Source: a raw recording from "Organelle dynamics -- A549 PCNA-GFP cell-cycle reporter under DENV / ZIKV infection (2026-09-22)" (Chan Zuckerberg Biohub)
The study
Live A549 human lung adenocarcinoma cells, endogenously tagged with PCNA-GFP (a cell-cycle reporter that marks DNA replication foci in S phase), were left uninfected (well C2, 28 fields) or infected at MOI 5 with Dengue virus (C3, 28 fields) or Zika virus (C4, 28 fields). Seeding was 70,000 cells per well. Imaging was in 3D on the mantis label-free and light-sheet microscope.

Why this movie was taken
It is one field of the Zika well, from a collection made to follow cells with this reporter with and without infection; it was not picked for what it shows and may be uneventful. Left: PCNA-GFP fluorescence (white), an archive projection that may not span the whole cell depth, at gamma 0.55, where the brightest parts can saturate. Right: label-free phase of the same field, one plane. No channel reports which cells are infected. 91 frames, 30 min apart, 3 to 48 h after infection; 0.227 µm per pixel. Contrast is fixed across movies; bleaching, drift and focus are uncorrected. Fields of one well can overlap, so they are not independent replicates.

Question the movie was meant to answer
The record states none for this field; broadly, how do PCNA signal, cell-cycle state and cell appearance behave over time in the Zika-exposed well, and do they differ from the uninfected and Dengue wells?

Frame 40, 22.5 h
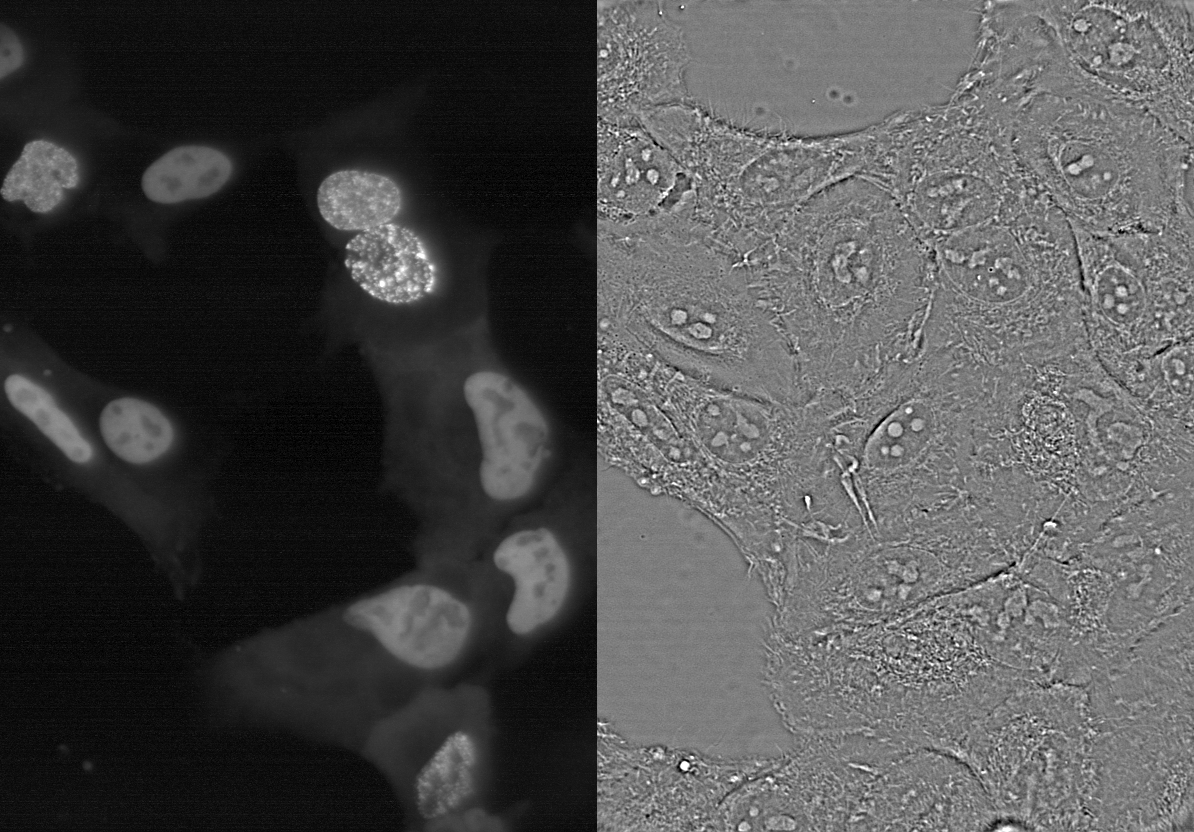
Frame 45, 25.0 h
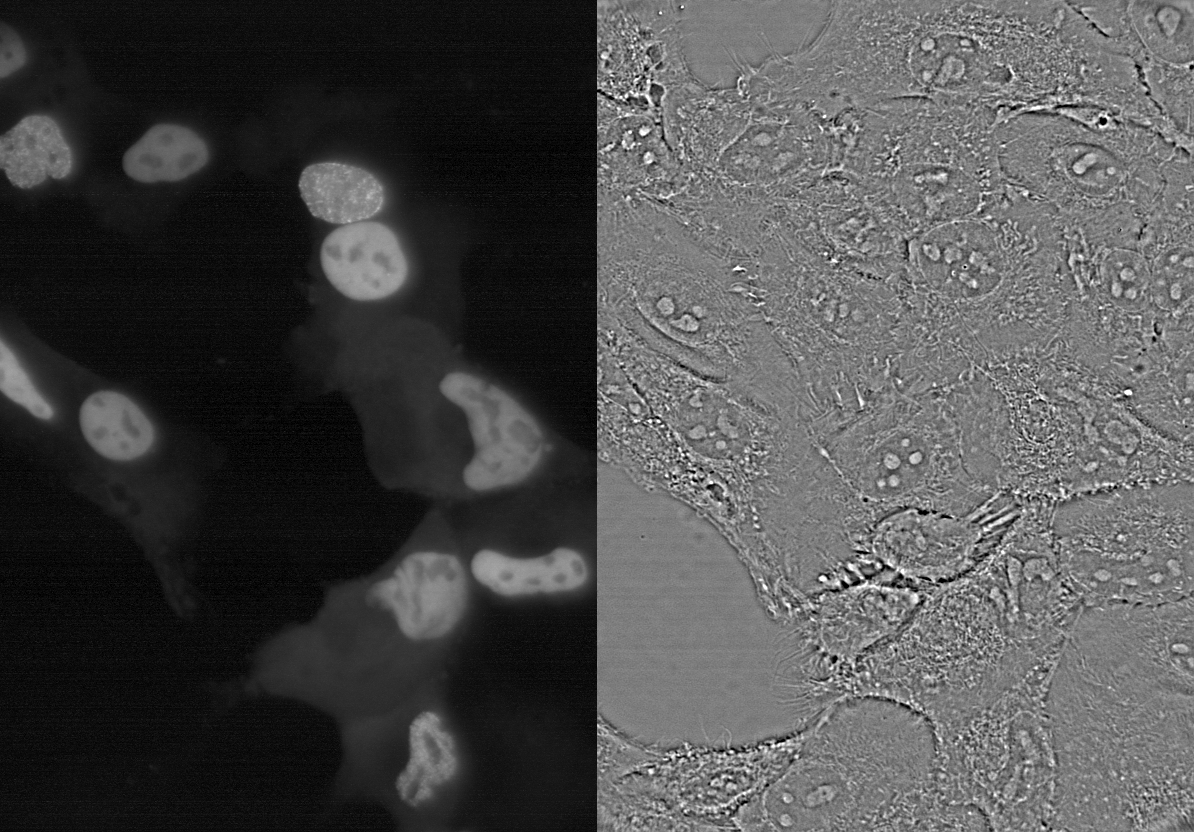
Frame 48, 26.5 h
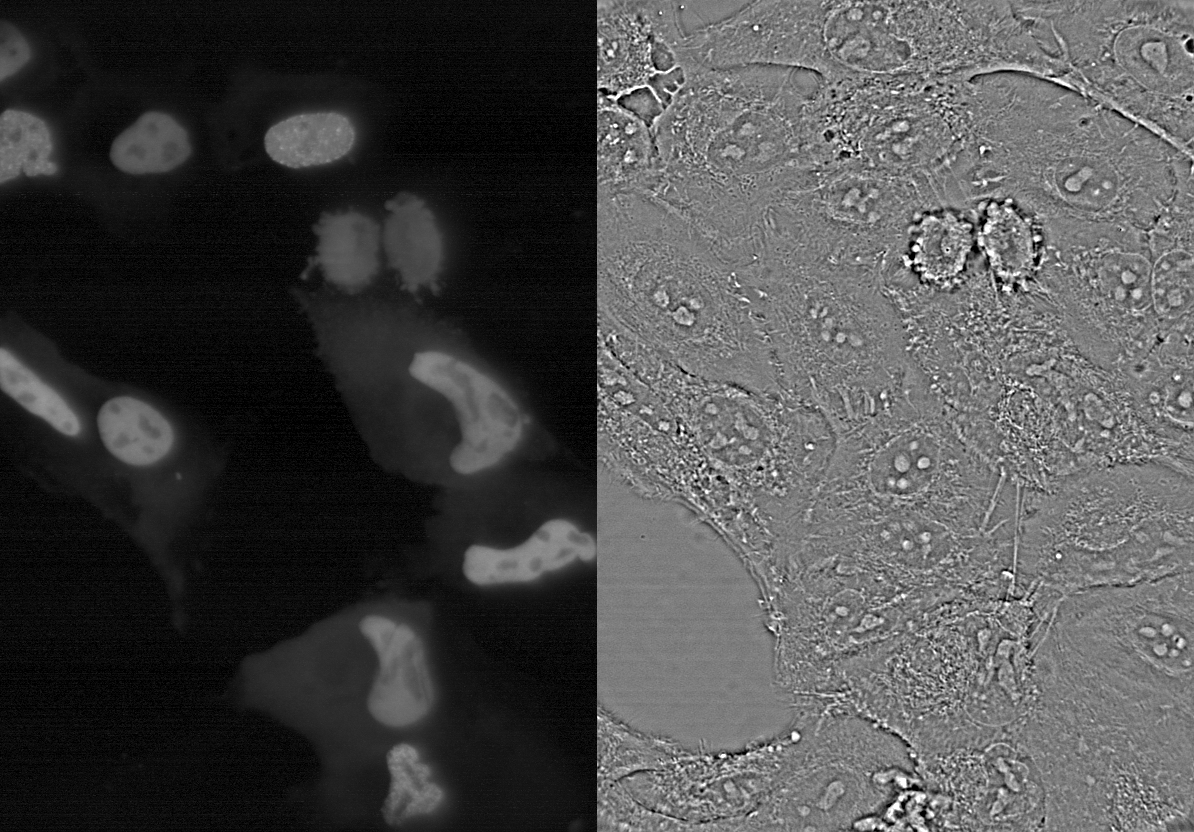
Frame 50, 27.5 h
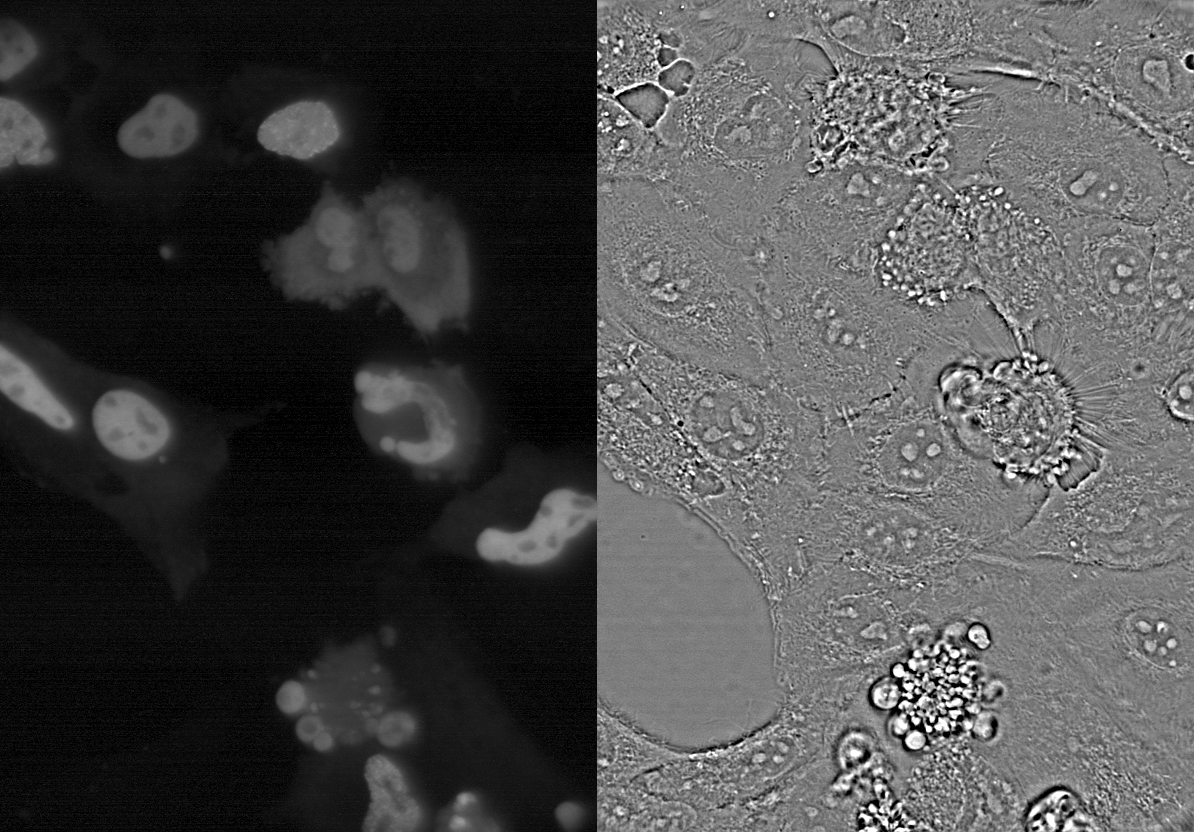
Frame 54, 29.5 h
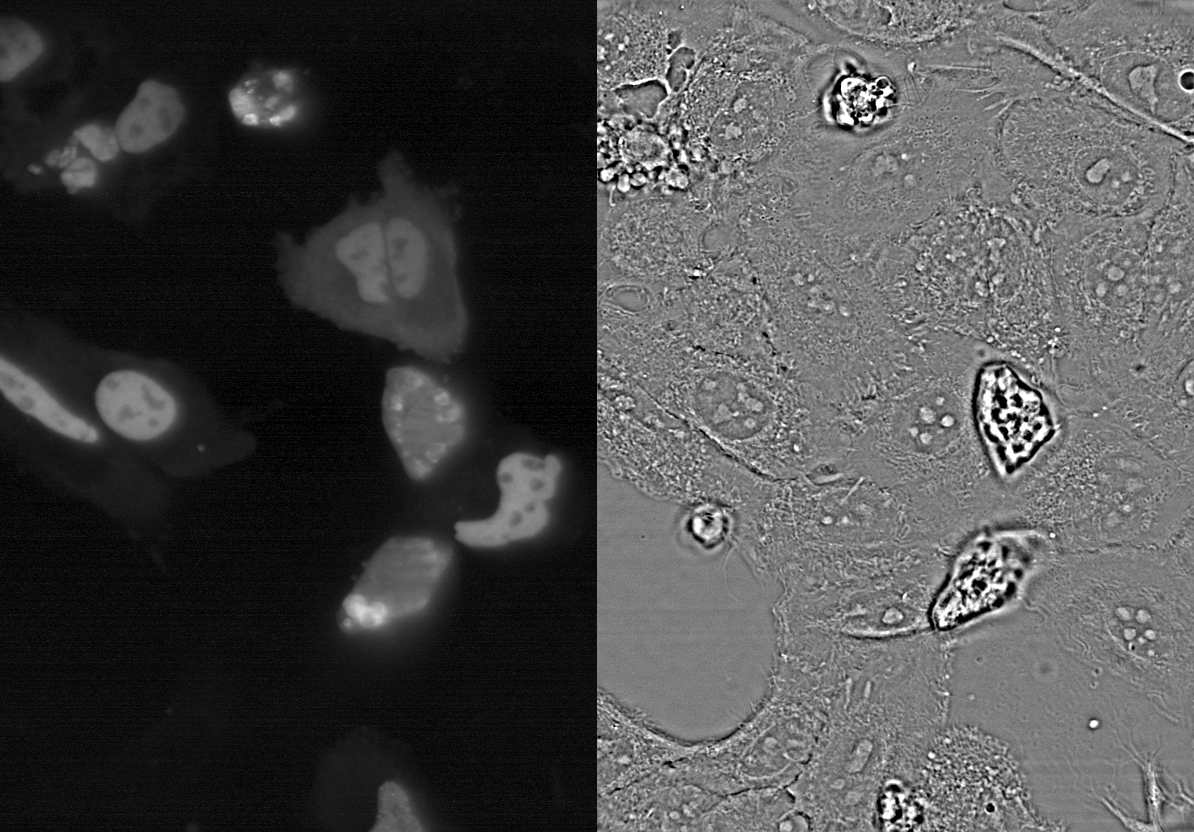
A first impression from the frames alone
Two cells lose replication foci without showing the bright late-S stage, then die. The large cell (about 8 to 9 h) and the pair's lower nucleus (22 to 23.5 h) gathered PCNA into a few very bright clusters, then released it abruptly, and both divided. The upper partner and the leftmost nucleus never showed this stage in the frames viewed. Their fine foci faded gradually from about 22.5 h into weakly speckled nuclei, and they broke down at 28.0 and 29.5 h. The notes read this as late S. It could instead be replication stalling or clamp loss before S is complete, an early sign of failure preceding collapse by several hours. The link to death is inference from two cells against two controls.

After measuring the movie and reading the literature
DNA-copying spots fade before some virus-exposed cells die
In three Zika fields and one dengue field, six nuclei lost or weakened their DNA-copying spots without first showing the usual bright final stage: four of them died within hours, one recovered and went on to that stage, and one left the view.

The decisive tests (EdU, DNA content, damage and infection markers, 3D stacks) could not be run, so a stop in DNA synthesis and a viral cause are inference.

A cell copying its DNA normally ends S phase with PCNA in a few very bright clusters and then releases it abruptly. The lower nucleus does this: contrast rises from about 0.13 to 0.287 at 23 h, drops to 0.066 by 24 h, and the cell divides. The large cell did so at 8.5 h.

Two neighbours did not. The upper nucleus entered S 1.5-2 h after its partner, weakened from about 24 h and fragmented at 28.0 h. The lobed nucleus weakened from 0.196 to 0.083 and fragmented at 29.5 h. The title overstates one point: foci stay visible in the upper nucleus until about 26 h and in the lobed one only weaken.

Counting the other fields, six nuclei in four virus fields faded before late S. Of five with known fate, four died and one recovered. In uninfected fields 17 of 18 traced S ends had the late peak. However, about 11 S phases in the virus fields also ended normally, so this concerns a minority.

The clearest case is in other2: foci gone within about 2 h, then a smooth intact nucleus for about 3 h, then fragmentation. The strongest counter-case is in other4: foci lost for about 4 h, regained, then late S. Fading therefore does not commit a cell to death. Finishing S does not protect either (a check and the daughters in this movie). Seventeen hours in S without a late stage lies inside the uninfected range of 12.5-18 h, so an ordinary long S cut short by death remains possible for the two named nuclei, as does fading as part of dying.

Could the projection have produced it? The movies are reduced, 8-bit, gamma-coded projections that may miss part of the depth, so fine foci can blur and a nucleus that lifts could lose contrast. Sharp neighbours in the same frames argue against a field-wide focus change. In other2 the nucleolar shadows stay crisp while foci vanish, which argues against local defocus. For the upper and lobed nuclei, foci in unseen planes are unlikely but not excluded. Contrast is divided by nuclear mean, so bleaching alone is a poor explanation.

Nearest paper opened: low-dose hydroxyurea removes mid- and late-S PCNA patterns in HeLa cells that still divide (PMC3447815). What is left is a small, uncontrolled case in flavivirus-exposed cells.

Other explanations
1. Part of dying: an already failing cell dissolves or weakens its foci. About 0.3. For: 4 of 5 with known fate died; the upper nucleus drops fastest at frames 47-50 as its area and mean fall and phase shows retraction and vacuoles; the lobed nucleus is blebbing while it fades. Against: about 3 h of intact, smooth nucleus in other2; recovery in other4. It grades into the preferred view.
2. Ordinary mid-S dimming, with S cut short by an unrelated death. About 0.12. For: uninfected nuclei dip to about 0.12 (other7) or just above 0.10 in mid-S and one S phase lasted about 18 h, so 17 h without a late stage is not outside normal; death is common in these wells. Against: the fading nuclei fall below 0.10.
3. Normal late S or quiet entry to G2. About 0.03. Against: late clusters in the lower partner and in 17 of 18 traced uninfected S ends.
4. Projection, focus or bleaching. About 0.03. See full report.
5. A well effect unrelated to virus (density, medium, light) cuts across all of these and cannot be excluded with one well per condition.

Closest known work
Nearest opened: PMC3447815 (selected passages). Live endogenous PCNA in HeLa; low-dose hydroxyurea more than doubled S transit and removed mid- and late-S patterns. Same: S without the ordered late PCNA pattern under replication stress. Differs: drug, not virus; cells completed S and divided. Left as new: fading in flavivirus-exposed cells, with death in 4 of 5 of known fate and reversal in 1.
Abstract openings only, not opened: PMC9093132 (Zika, DNA damage and mitotic catastrophe in neural progenitors), PMC9606669 (Zika, double-strand breaks, DNA-PKcs), PMC9937006 (coronavirus proteins bind DNA polymerase delta, S arrest), PMC5303270 (Zika, centrosomes and spindle). None, as far as the openings show, follows PCNA foci live.

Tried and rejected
- The 0.10 threshold splits S episodes by construction, so episode minima above 0.10 are not independent evidence; whole traces and images were used.
- Automatic linking switches nuclei and treats apoptotic fragments as high contrast (main track 12 after frame 50, tracks 14, 19-21; set aside). Not every uninfected S end was checked by eye, and some scored tracks may be pieces of one nucleus.
- A main-movie nucleus at the bottom fades within 5 h of S onset (0.14 to 0.08, frames 39-48), while folding and leaving the frame; it looks intact at frame 60. Not counted. If counted, it would be a fade without death by then.
- Dengue track 11 dips near frame 65 and track 10 dips briefly at frames 61-65 before a late peak; the dips were not inspected and not counted.
- Death in uninfected fields was not counted systematically. Contact sheets were looked at, and other7 has fragmented-looking small nuclei; their earlier S history was not traced.
- No formal rate comparison: sisters, fields and frames are not independent, one well per condition, and the cases were chosen after seeing them.

